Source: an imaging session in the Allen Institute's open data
# VIP cells in visual cortex stayed quiet through a mouse's first omitted images

For 24 sessions this mouse had watched the same eight photographs flash in an unbroken rhythm. On the day of this recording, according to its training record, a flash was left out for the first time. VIP interneurons in visual cortex are known to become active during such gaps, and their activity is often read as a signal of surprise. On that reading, the first gaps should have produced the largest responses.

They produced almost none. The cells fell silent when the task began and stayed nearly so through nine minutes and about thirty omissions. Then the response appeared, in ten of eleven cells, and it persisted for the rest of the hour. Once the images stopped altogether, the cells stayed active even while the mouse rested. They behaved as though the familiar images held them down, with a grip that was tightest at the start.

## The circuit and the experiment

VIP cells are inhibitory neurons named for the vasoactive intestinal peptide they make. Their main targets are other inhibitory neurons, the somatostatin cells, which inhibit the dendrites of excitatory pyramidal cells. Active VIP cells can therefore free pyramidal cells from inhibition. Somatostatin cells inhibit VIP cells in return, and the two types prefer opposite conditions: weak contrast favours VIP cells and strong contrast favours somatostatin cells (Millman and colleagues, eLife, 2020). VIP cells are also excited by acetylcholine from the basal forebrain (Alitto and Dan, Frontiers in Systems Neuroscience, 2013), which links them to arousal.

Eleven VIP cells were imaged with the calcium indicator GCaMP6f, 175 micrometres deep in layer 2/3 of primary visual cortex, in an adult male mouse. For an hour an image appeared for 0.25 seconds in every 0.75, with grey in between. The mouse earned water by licking when the image changed, and 160 flashes were omitted at random. Five minutes of grey screen came before and after the task, and ten showings of a 30-second film ended the session.

The mouse was eager and impatient. It caught 98 of 122 changes, but also licked at 10 of 18 sham changes, and it cut short 83% of trials by licking early. It hardly ran, averaging 0.8 cm per second during the task.

Activity below is fluorescence above each cell's median level during the task, as a percentage of that level, averaged over the cells unless stated otherwise. That level includes a large constant background, so the percentages probably understate the true changes, most of all in dim cells. An omission response is the rise from just before the missing flash to about the time of the next one. Pupil diameter is a percentage of its task median.

## The omission response was absent at first

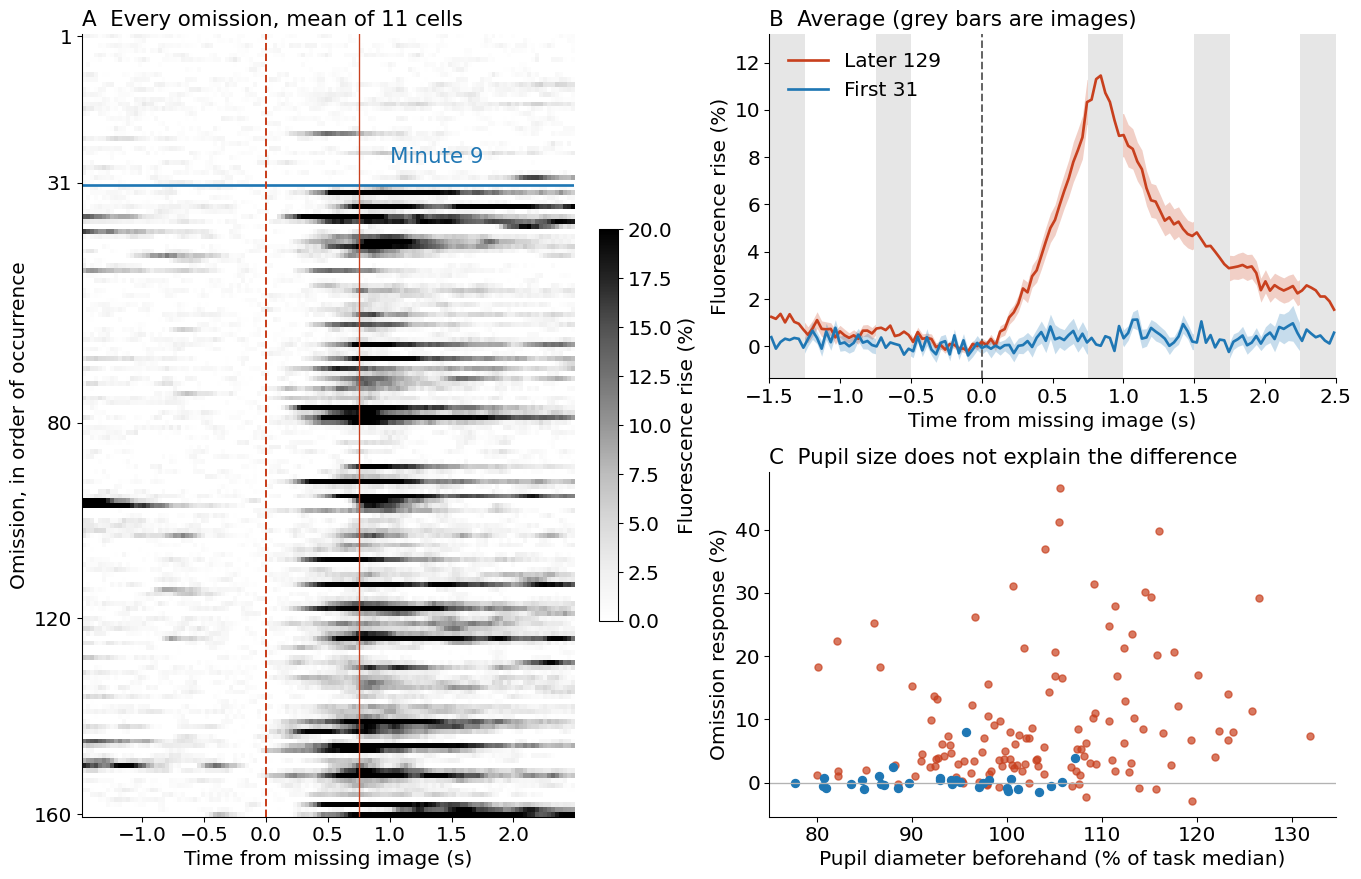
The first 20 omissions raised VIP fluorescence by 0.1% or less on average, and the first 31 by 0.3%, indistinguishable from ordinary flashes. Only two of those 31 gave even a modest response. The 33rd omission, nine and a half minutes into the task, produced a rise of 41%, the second largest of the day.

The sharpest division falls after the 31st omission, give or take about three. A division this clear never arose in 5,000 random reorderings of the trials, although a rise spread over several minutes fits almost as well as a sudden step. The remaining 129 omissions gave a mean response of 9.1% and a median of 5.6%, with no significant trend up or down over the next 50 minutes (panels A and B).

The mouse was working throughout the quiet period. It caught 13 of 14 changes and began 13 bouts of licking a minute, compared with 15 later. Its pupil was smaller early on, and pupil size did matter: later responses averaged 6.6% in the third of trials with the smallest pupil and 11.8% in the third with the largest. Yet later omissions matched to the early ones for pupil size and walking speed still gave 7.6%, against 0.3% (panel C). Matching for which image was on show left the difference intact too.

The tissue drifted slightly sideways at about the time of the switch, but a change of focus is an unlikely explanation. The cells' resting brightness changed little. The surrounding mesh of VIP axons and dendrites, whose signal should depend little on exact focus, showed the same switch.

In this mouse, then, breaking a long-familiar rhythm for the first time was not enough to produce detectable VIP activity. Something else had to permit it.

## The early silence covered more than omissions

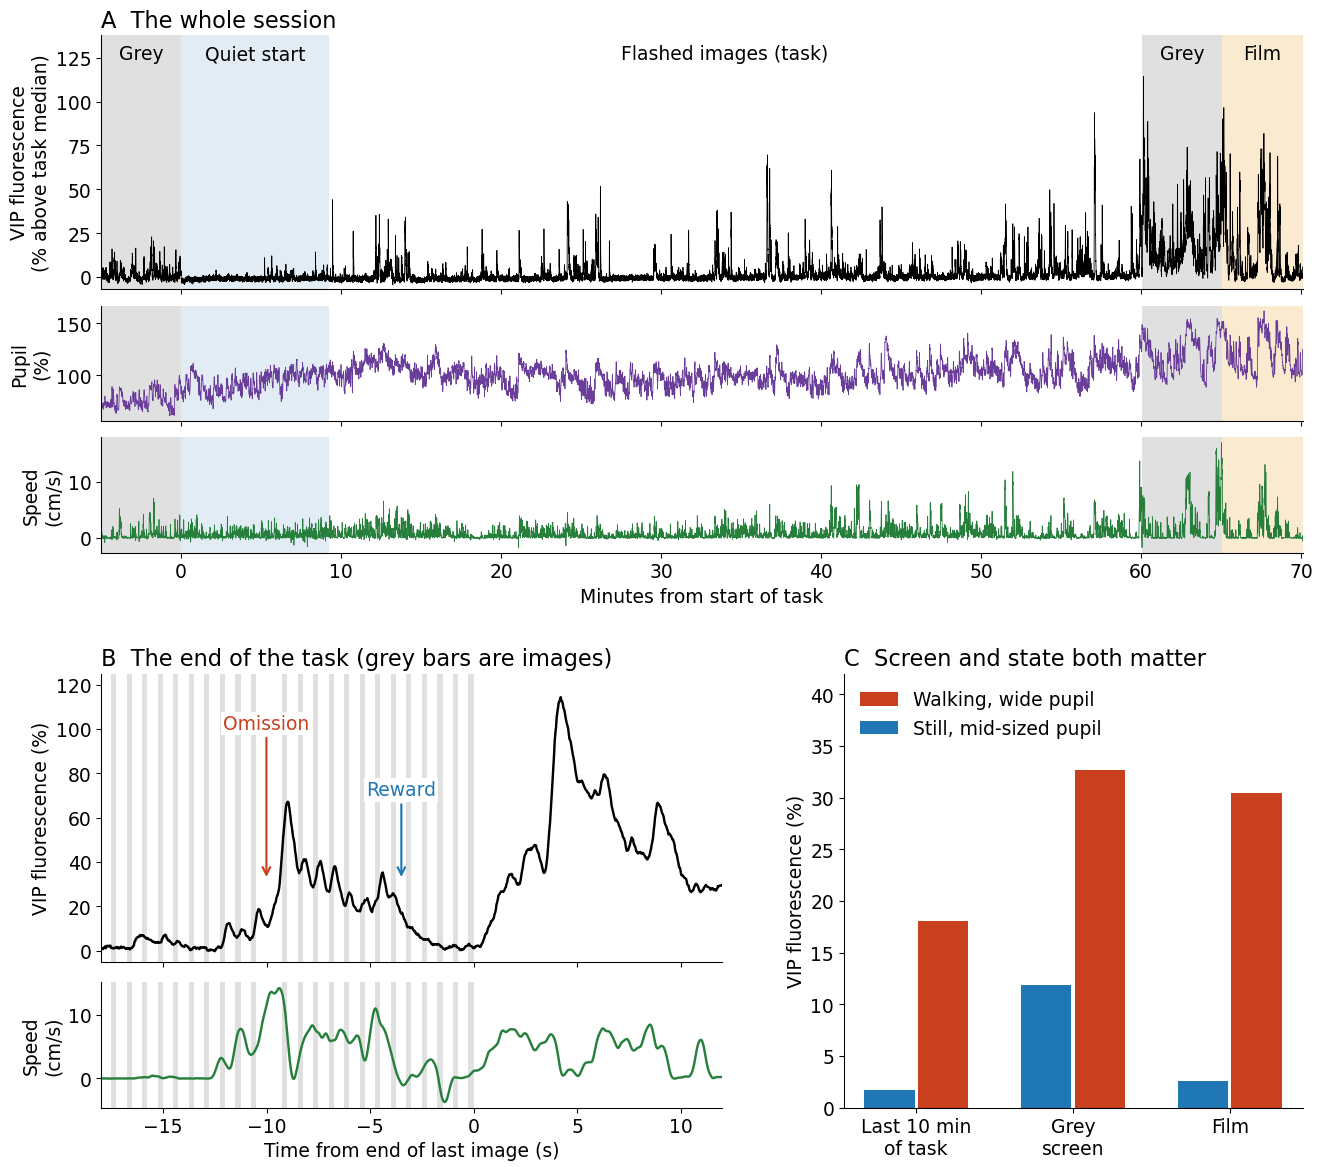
One tempting explanation is that the circuit needed thirty examples to learn about omissions. The rest of the cells' activity points to something broader (panel A).

On the grey screen before the task, the cells produced 2.9 bursts a minute, a burst being a brief rise of at least ten percentage points in their average fluorescence. Six of them were clearly active, and so evidently healthy and in view. When the images began, the rate fell to 0.3 a minute, and firing inferred from the calcium signal fell about ninefold. This happened even though the pupil widened from 77% to 94%, a change that would usually go with more VIP activity. The silence was almost total for five minutes, after which a little activity crept back.

After the ninth minute, bursts returned at 3.1 a minute. Omissions accounted for a third of them, in only 4% of the time. But bursts unrelated to omissions had also become ten times as frequent, rising from 0.2 to 2.1 a minute. The cells had become more active in general.

A plausible mechanism is that the image stream initially drives inhibition strong enough to keep VIP cells below threshold even through a gap. Somatostatin cells are the obvious source, since familiar images activate them in this task (Najafi and colleagues, iScience, 2025). If that inhibition weakened over minutes, or if background excitation grew, omission responses and other bursts would emerge together. A firing threshold could make such a gradual change look abrupt. This is a guess, because inhibition was not measured, and learning could have contributed as well.

## Activity climbs through the gap until an image cuts it off

Once present, the response had the form reported for VIP cells with familiar images (Garrett and colleagues, eLife, 2020). Fluorescence began to rise steeply about 0.15 seconds after the image was due, or 0.65 seconds after the previous image had vanished. It climbed almost linearly to a peak of 11% and turned downward about 0.09 seconds after the next image appeared. Inferred firing was back near baseline within about 0.15 seconds of that image. The cells thus took more than half a second to build up and little more than a tenth of a second to shut down.

The ordinary half-second gap held a miniature version of this climb. Fluorescence turned upward about a quarter of a second after each image vanished and gained 0.6% on average before the next one cut it off, while inferred firing tripled from a very low level. This ramp between regular flashes, prominent in published recordings, was also missing during the first nine minutes.

Movement does not account for the omission response. It was 7.4% in the 15 later omissions during which the mouse neither walked nor licked, and saccades almost never fell within a gap. Removing the whole of the surrounding background signal reduced the mean response only from 9.1% to 8.1%.

The timing suits slow recovery from inhibition that each image quickly restores. Electrical recordings in the same task support this view: firing in visual cortex ramps through an omission without a break at the moment the image was due (Nitzan and Buzsáki, Science Advances, 2025). One detail here leaves room for expectation, however. The steep part of the rise began at about the time the missing image would have reached cortex. With only one flash rhythm, a learned prediction and a recovery that happens to take that long cannot be separated.

## After the task, a blank screen kept the cells active at rest

VIP fluorescence reached its highest level of the session, 114%, at 4.2 seconds after the last image (panel B of the session figure). This single event cannot be credited to the blank screen alone. The mouse had begun walking 12 seconds before the task ended, and the cells averaged 30% for much of that time with the images still running. They fell quiet as it paused to drink a last reward, then climbed as the images stopped and it set off again. Bursts of more than 90% also occurred late in the task and during the film.

The five minutes of grey that followed are better evidence. Activity stayed high throughout, averaging 20%, with 12.6 bursts a minute. Part of this was arousal, because the mouse walked more and its pupil averaged 121%. But the difference survived in moments when the mouse was still and its pupil lay between 95% and 115%. In those moments activity was 1.7% in the last ten minutes of the task, 11.9% on the grey screen and 2.6% during the film that followed (panel C). All eleven cells were most active on grey, including the one that ignored omissions. The fall during the film argues against slow drift in the recording, and it suggests that patterned input can restrain these cells without any task.

That restraint gave way under strong arousal. When the mouse walked with its pupil above 130%, activity was 30% during the film, about the same as the 33% on grey. It reached 18% in the few such moments in the last ten minutes of the task.

A blank screen was not sufficient on its own. The same grey before the task gave only 1.5%, at a time when the pupil was much smaller. Sustained activity at rest probably required both an absence of images and a state that had built up over the hour. That state could be arousal, a rebound from prolonged suppression, or both.

## The cells respond together, and unreliably

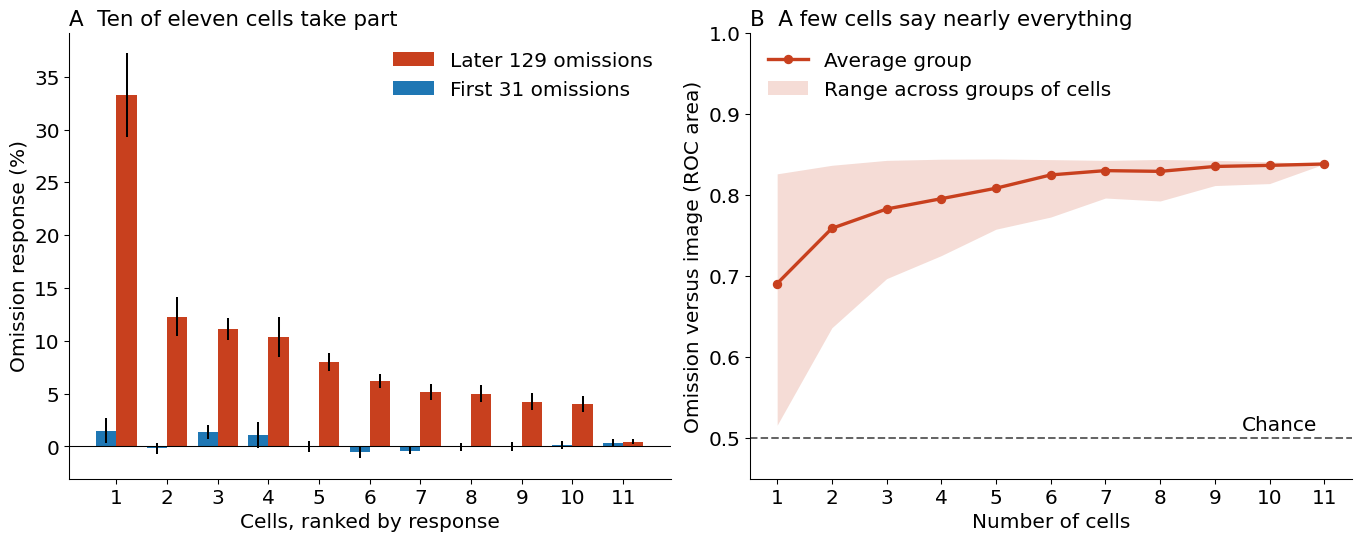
Ten of the eleven cells responded to the later omissions (panel A). One of the brightest gave a mean rise of 33%, and the other nine gave 4% to 12%. None had a convincing response during the first 31.

The response varied greatly from one gap to the next. Only 76 of the 129 later omissions, or 59%, produced a rise larger than 95% of ordinary flashes did. The strongest quarter supplied 65% of the total response. The cells tended to be strong or weak together, with an average correlation of 0.35 between pairs across omissions. Response size was unrelated to the time since the last omission, lick or reward.

This limits what a downstream neuron could learn by listening to more of them (panel B). On a scale where 0.5 is chance and 1 is perfect, an average single cell distinguished an omission from an ordinary flash with a score of 0.69 on held-out trials. Three cells reached 0.78, six reached 0.82 and all eleven reached 0.84. The best cell alone scored 0.83. For the first 31 omissions, the whole group scored 0.55, indistinguishable from chance. The likely reason for the ceiling is a shared input that varies from moment to moment, so that when one cell misses a gap its neighbours tend to miss it too.

The mouse did react to the gaps. After the ninth minute, when it had not just been licking, it licked at 68% of the images that followed an omission, compared with 28% of ordinary repeats. It seems to have treated the returning image as a change. The VIP response did not predict this mistake, averaging 10.2% before a lick and 8.3% otherwise, well within chance variation. The same tendency may have been present while the cells were silent, at 48% against 24%, although that rests on only 21 omissions. Nothing here suggests that these particular cells drove the decision.

## Reward widened the pupil without exciting the cells

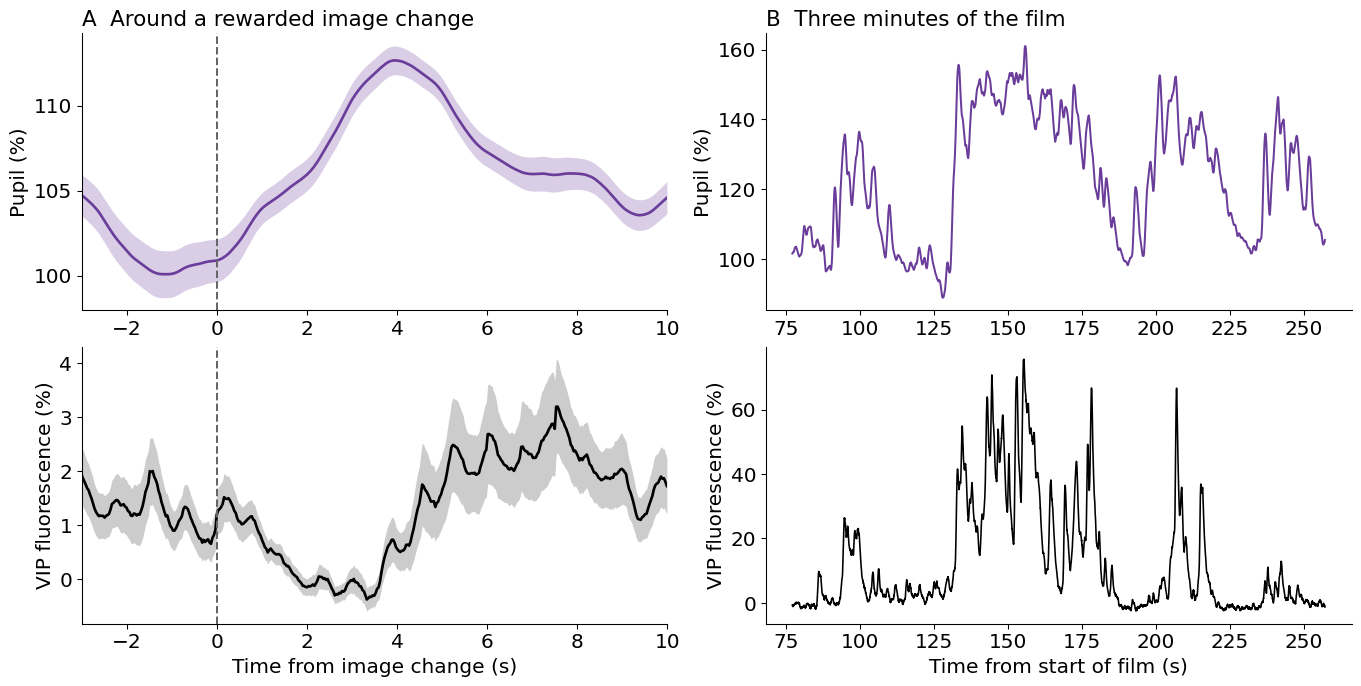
After the task, VIP activity followed the animal's state closely, as expected of this cell type. It correlated at 0.63 with pupil diameter and 0.56 with walking speed. The cells predicted 36% of the variance in pupil size in held-out stretches, and the best single cell did about as well as all eleven. During the film, mean activity ranged from 1% to 32% across identical showings and tracked the pupil from one showing to the next, with a correlation of 0.87. Panel B shows part of this period. The film's content had a real but weak hold, with a correlation of only 0.16 between showings.

During the task the correlation with the pupil was only 0.24, largely because the mouse was seldom so aroused. Its pupil exceeded 125% for 2% of the task and about 40% of the time afterwards, and without those moments the correlation was about 0.2 in both periods.

Around rewards, the pupil and the cells moved in opposite directions (panel A). A rewarded change widened the pupil by 12%, with a peak at four seconds. Meanwhile VIP fluorescence slipped from 1.4% to about zero between 1.5 and 3.5 seconds. It recovered as drinking ended, with an overshoot that was not reliable across trials. The dip is small and may not be caused by reward. Activity was similarly low after missed changes, when the mouse licked too late for water, and licking moves the brain slightly. The firm result is that water and a large dilation together failed to activate the cells during drinking.

Eye movements were not a dependable trigger either. A few large bursts followed saccades, but activity rose after only about half of the 50 or so saccades made after the task's ninth minute.

The reward result contrasts with the activation of most VIP cells across cortex, visual cortex included, by reward and punishment during early learning of an auditory task (Szadai and colleagues, eLife, 2022). Here the reward was thoroughly expected, and images kept flashing while the mouse drank. Either could explain the difference. The second would fit the rest of this session, in which moderate arousal did little to VIP cells while the images ran.

## The cells said little about which image was shown

The image change, which was the event the mouse was trained to detect, moved VIP fluorescence by −0.1% over the interval in which an omission raised it by 9.1%. All eleven cells together identified which of the eight images was on show in 19% of held-out flashes. Chance is 12.5%, and shuffled image labels occasionally reached 18%.

The clearest selectivity appeared in the gaps. The cell with the largest omission response climbed by 3% to 4% between flashes of two particular images and fell back with each flash, while three other images barely moved it. Its inferred firing was about equally low during the flashes of both sets, but late in the gap it was about four times as high after those two. Such a pattern could be a rebound from inhibition that differs between images, or a delayed excitation. The identity of the preceding image had no significant effect on the size of the population's omission response.

## What this session suggests

One arrangement would account for most of these observations. VIP cells receive a shared, fluctuating excitation related to arousal, and each familiar image briefly opposes it with inhibition. A missing image exposes whatever excitation is present, the end of the task exposes it fully, and strong arousal can break through even while images run. Given their known connections, the cells would then loosen the inhibition on pyramidal dendrites when visual input is scarce or the animal is highly alert.

That arrangement is an interpretation of eleven cells in one mouse. Neither somatostatin nor pyramidal cells were recorded, and calcium imaging can miss sparse spikes, so the early silence may have concealed weak responses. Time in the task and experience of omissions also advanced together. The same mouse's next session could tell them apart. If the cells learned about omissions on this day, they should respond from the first gap on the next. If the start of the image stream suppresses them, the quiet opening minutes should return.

